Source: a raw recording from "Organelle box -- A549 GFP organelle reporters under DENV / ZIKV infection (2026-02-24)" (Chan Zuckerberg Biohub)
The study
Live A549 human lung adenocarcinoma cells, each well carrying one GFP-tagged organelle marker, were imaged every 6 h on a spinning-disk confocal under four conditions: two uninfected wells, Dengue virus and Zika virus. The collection allows organelles to be compared between infected and uninfected cells over time.

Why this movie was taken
It is one uninfected control field, from well B6; the other uninfected well for this marker is A6. Left panel: GFP-tagged PEX3, a peroxisome marker, shown in grey as a maximum projection that may not span the full cell depth (gamma 0.7, fixed contrast; the brightest parts can saturate). Right panel: label-free phase of the same field, one plane, reconstructed from brightfield. There are only 4 frames, at 0, 6, 12 and 18 h after the first frame; filming began a few hours after virus was added to the infected wells. Scale: 0.352 µm per pixel as stated. Cells can move, divide or detach unseen between frames. Bleaching, drift and focus are uncorrected. The machine-predicted nucleus and membrane channels are not shown. Nobody chose this field for what it shows, and fields of one well may overlap.

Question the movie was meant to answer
In uninfected cells, what do the PEX3-GFP signal and the cells look like over 18 h, and does either change, as a baseline for the infected wells?

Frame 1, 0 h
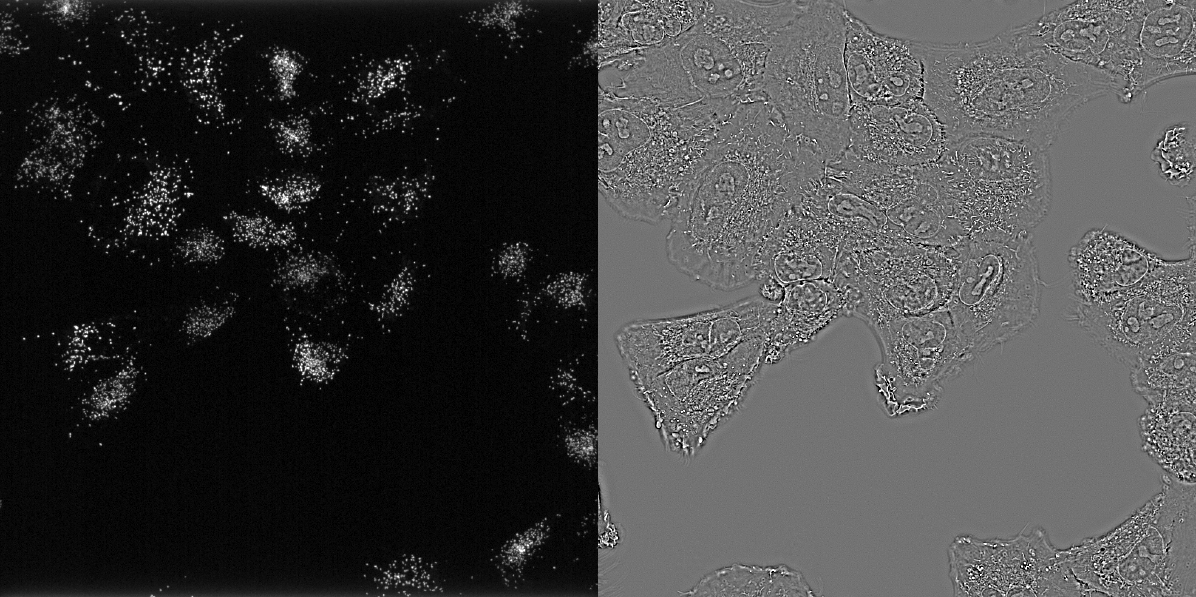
These A549 cells maintain a population of peroxisomes, single-membrane organelles that oxidise very-long-chain fatty acids, help make ether lipids and handle hydrogen peroxide. PEX3 sits in their membrane and docks PEX19, which delivers newly made membrane proteins. New peroxisomes arise by growth and division or from precursor vesicles, old ones are removed by pexophagy, and microtubule motors position them. In other work, peroxisomes also carry the antiviral adaptor MAVS, and Dengue and Zika capsid proteins bind PEX19; Zika capsid also lowers peroxisome numbers in A549 cells, though apparently not through that binding (PMC8874546). This uninfected field therefore shows how much the compartment varies without virus.

The cells now look healthy and subconfluent: spread epithelial islands with clear nuclei and nucleoli border open substrate, which takes up a little over a third of the field, and the edge cells extend thin lamellae onto it. PEX3-GFP is confined to separate puncta, with little diffuse or reticular signal, as expected for a membrane protein targeted to peroxisomes. Most cells gather them near the nucleus, with a few farther out; broad, flat cells scatter theirs more widely, while smaller ones pack them densely. Punctum brightness and density differ between neighbours, probably reflecting tagged-protein level, peroxisome number, and cell thickness or focus. One rounded, granular body above the right-hand island, cut by the field edge, shows no visible nucleus and no PEX3 puncta. It may be a dying cell or a fragment, or the thick ruffled margin of a cell lying mostly outside the field, since another edge cell's ruffled tip looks similar.

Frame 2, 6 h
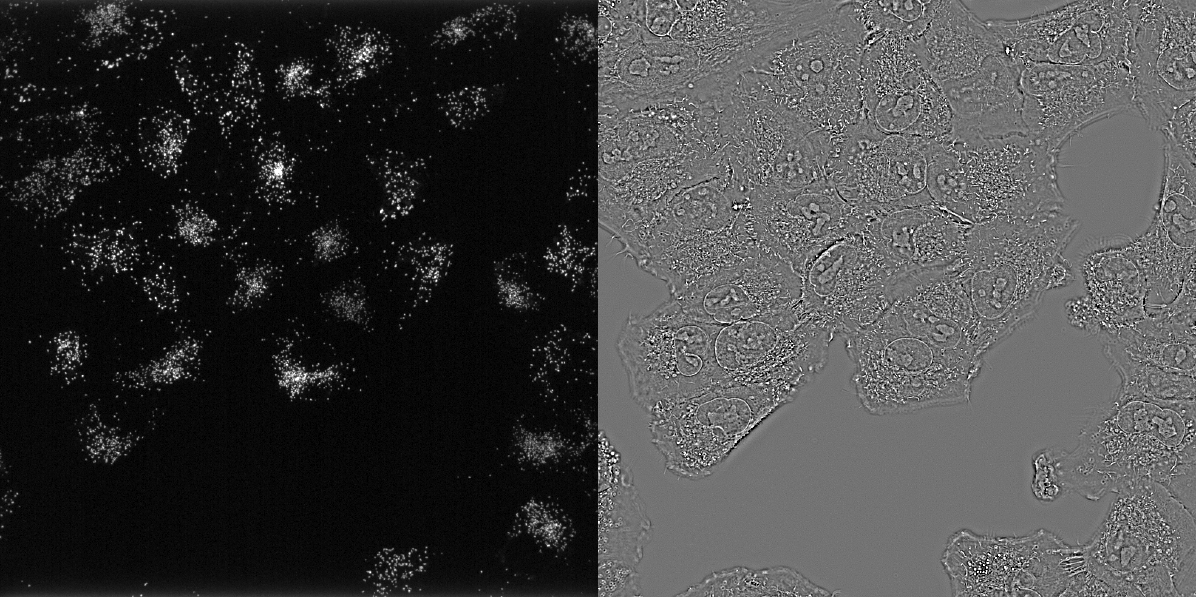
The epithelial cells are migrating and re-spreading while their peroxisome compartment stays intact. Bare substrate falls from about 38% to 25% of the field. The main island has reshaped its free margin: the tapered, rough-edged cell at its lower border now has a broad front. The island also advances toward the cells on its right until they nearly touch, and another cell front comes in from the opposite edge of the field. Actin-driven protrusion and shifting adhesions probably power this, though six hours is too long to trace each cell or exclude unseen divisions.

PEX3-GFP remains in discrete puncta, at about 60 detected per 1000 µm² of cell-covered area in both frames, so peroxisomes are being maintained and mainly repositioned with their cells. One cell now holds a tight focus within its cloud, clearly brighter than any other cluster, perhaps from dynein-driven gathering near the centrosome, or from overlap in a thick region. An edge cell's peroxisomes curve around the free-edge side of its nucleus; in what looks like the same cell they already lay on that side at 0 h, as a compact cloud.

The rounded body noted earlier is gone, and spread cells occupy that area. It may have detached, moved off or flattened; a mitotic cell is less likely, because it held no detectable peroxisomes. Another granular mass by the lower right cells is joined to them by a thin lamella and is almost free of PEX3, so it is probably a thick, ruffled protrusion rather than a separate cell.

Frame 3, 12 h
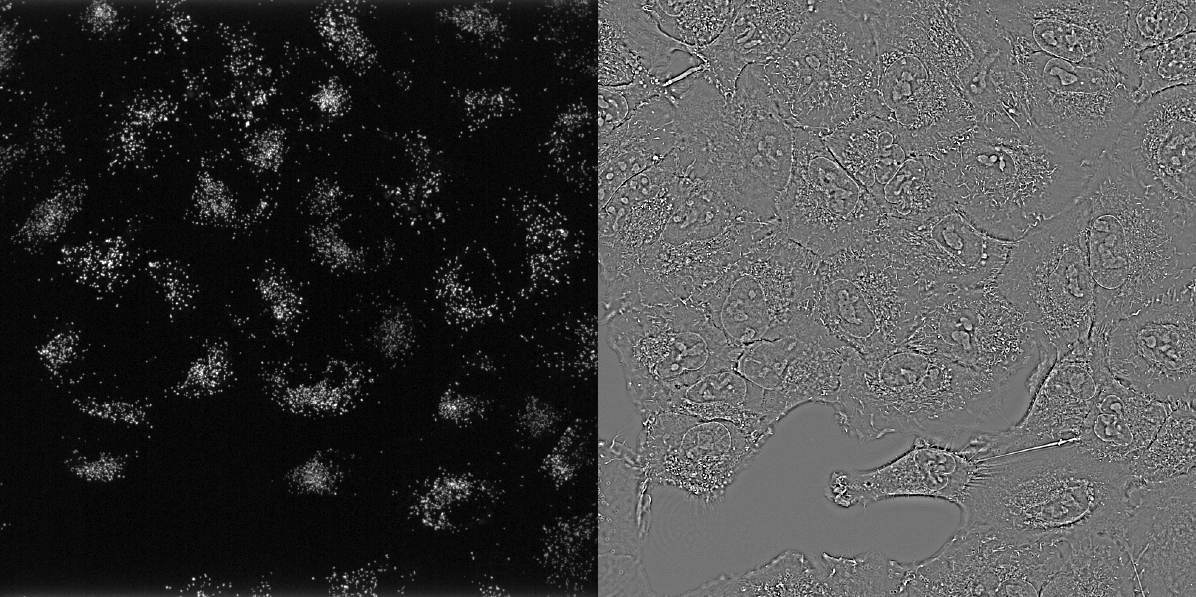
The uninfected cells are closing their open space, now about 9% of the field: broad flat cells fill the notch at the upper right, and the central and right-hand islands have joined, leaving one large pocket below and a narrow strip at the left edge of the field. Spreading and collective migration, probably Rac- and Arp2/3-driven, could account for this; division may contribute, but six-hour gaps hide it.

In the pocket, a stretched cell remains tied to its right-hand neighbours by thin fibres, probably retraction fibres left at adhesions as it pulls away. Its peroxisomes gather beside the nucleus, on the side toward its granular far tip. That tip resembles the granular protrusion seen at 6 h, so it may be the same cell advancing into the gap, though this cannot be traced.

PEX3-GFP remains punctate, again at about 60 detected puncta per 1000 µm² of cell-covered area and with nearly unchanged punctum brightness, so the compartment persists while cells rearrange. The tight focus seen at 6 h is absent from the apparent matching cell, consistent with reversible clustering or overlap. By contrast, an edge cell's crescent persists and broadens on the free-edge side of its nucleus, suggesting that peroxisome placement can follow cell polarity or available cytoplasm without infection.

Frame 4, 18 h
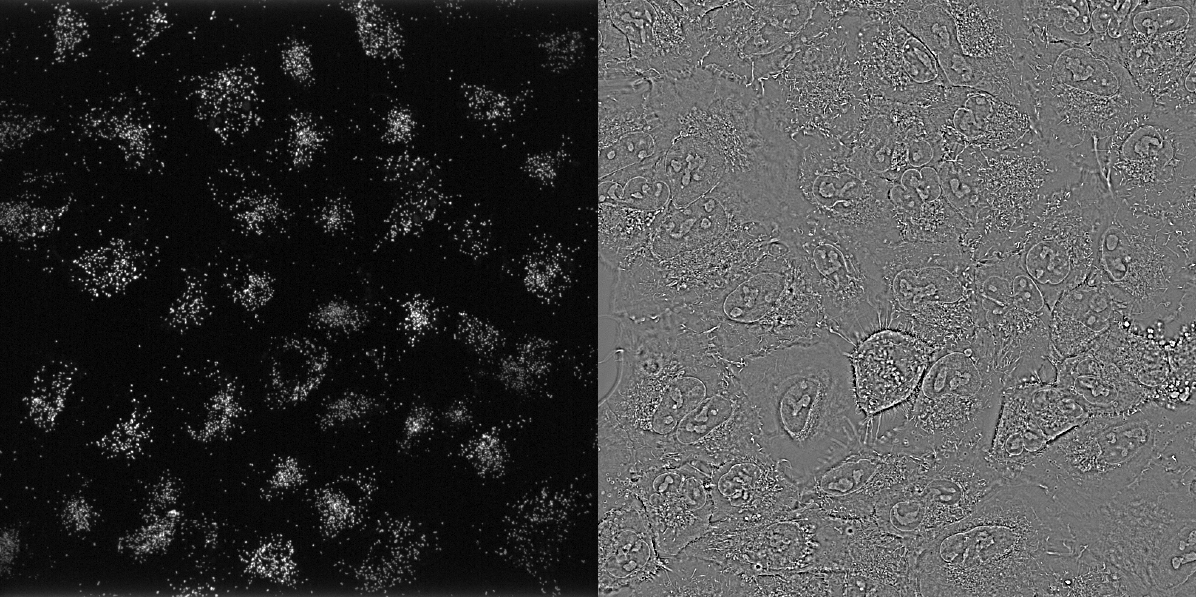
The uninfected cells have closed the remaining pocket and form an almost continuous sheet, with under 2% of the field bare. Nuclei have risen from roughly 27 at 0 h to about 47, nearly in step with the covered area, so the cells have filled the space without packing much more tightly. Spreading alone cannot add nuclei, so cells must have divided, moved in from outside, or both. A mean interval between A549 divisions of about 21 h (PMC4964947) would make proliferation alone roughly sufficient. Several cells can be matched near their 12 h positions, so a field shift is unlikely to explain the closure.

Near the former pocket, one cell has rounded up with a thick, refractile edge and radiating retraction fibres, and no distinct nucleus is visible. Its peroxisomes form an uneven ring, about 15 to 18 µm across, around a PEX3-poor centre. This fits a cell in mitosis, when chromosomes and spindle would exclude organelles from the middle, but without a DNA marker, contraction for another reason remains possible. At the right edge, a vesiculated, blebbed cell body carries only scattered PEX3 puncta; a denser cloud lies just beside it, in the same cell or a neighbour. It may be dying.

Elsewhere PEX3-GFP remains punctate, still at about 60 detected puncta per 1000 µm² of covered area and without diffuse signal. Typical punctum brightness is only about 12% below 0 h, small enough for bleaching or focus. The baseline is therefore a persistent peroxisome compartment whose arrangement varies with cell shape and probably cell-cycle state; total signal rises with cell cover, so infected cells should be compared per cell or per covered area.

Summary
A549 cells keep peroxisomes by importing membrane proteins through PEX3 and PEX19, by growth and division, and by pexophagy, while microtubule motors position them. Here these organelles persisted while the epithelium closed its open space, from about 38% of the field at 0 h to 25%, 9% and under 2%. At 0 h, spread islands bordered bare substrate, and PEX3-GFP marked discrete puncta, mostly near nuclei but scattered in broad flat cells. By 6 h, margin cells had re-spread and one cell held a tight bright PEX3 focus. By 12 h, the islands had joined around one large pocket, where a stretched cell trailed probable retraction fibres; the 6 h focus was no longer evident, while an edge cell's peroxisome crescent had broadened. By 18 h, an almost continuous sheet filled the field, with about 47 nuclei against roughly 27 at the start. One cell had rounded, its peroxisomes surrounding a PEX3-poor centre, and a blebbed cell body lay at the right edge. Migration and spreading probably moved the margins, but the added nuclei require division, entry from outside the field, or both; six-hour gaps hide individual histories. Cells matched between frames argue against a field shift.

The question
This movie answers the question largely, for one field. In all four frames, uninfected cells keep PEX3-GFP in discrete puncta, at a steady 58 to 62 detected per 1000 µm² of cell-covered area, with no shift to diffuse signal. Detected puncta in the whole field rise about 1.7-fold, in step with cell cover and nuclei, so raw totals would mislead. Median punctum brightness falls about 12% and signal per covered area about 15%, small enough for bleaching, focus or flatter cells to explain. A second B6 field and one A6 field close in the same way, with 49 to 65 puncta per 1000 µm² and similar slight dimming. Infected wells should be compared per cell or per covered area at similar density. Touching puncta in dense clouds are undercounted, the projection may miss depth, bright parts can saturate, and two wells cannot define well-to-well variation.

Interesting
1. The peroxisomes of one edge cell form a crescent on the free-edge side of the nucleus at 6 and 12 h, and in what looks like the same cell they already lay on that side at 0 h. This could reflect polarity along microtubules, or simply more cytoplasm there. The arrangement is clear, but the cell's identity and the cause are uncertain. Minutes-scale imaging with centrosome and microtubule markers, plus nocodazole, would test it.

2. The rounded cell at 18 h has peroxisomes around a PEX3-poor centre. Mitosis is likely: in other uninfected fields, paired cells that look recently divided share its refractile edge and PEX3 puncta spread through the cell body, and some its retraction fibres. Contraction remains an alternative. In HeLa and HEK293 cells peroxisomes gather at the spindle poles during mitosis (PMC2633614), and no such two-pole clustering is evident here. A DNA dye with frequent z-stacks would settle the stage and show how peroxisomes are shared between daughters.

3. Neighbouring cells differ in every frame: some carry bright, coarse puncta, others dim, fine ones. This could mean differing tag expression, peroxisome abundance or focal depth, and I am only moderately confident that it is biological. Full z-stacks with PMP70 and catalase staining would separate these, and lineage tracking would show whether the state is inherited.

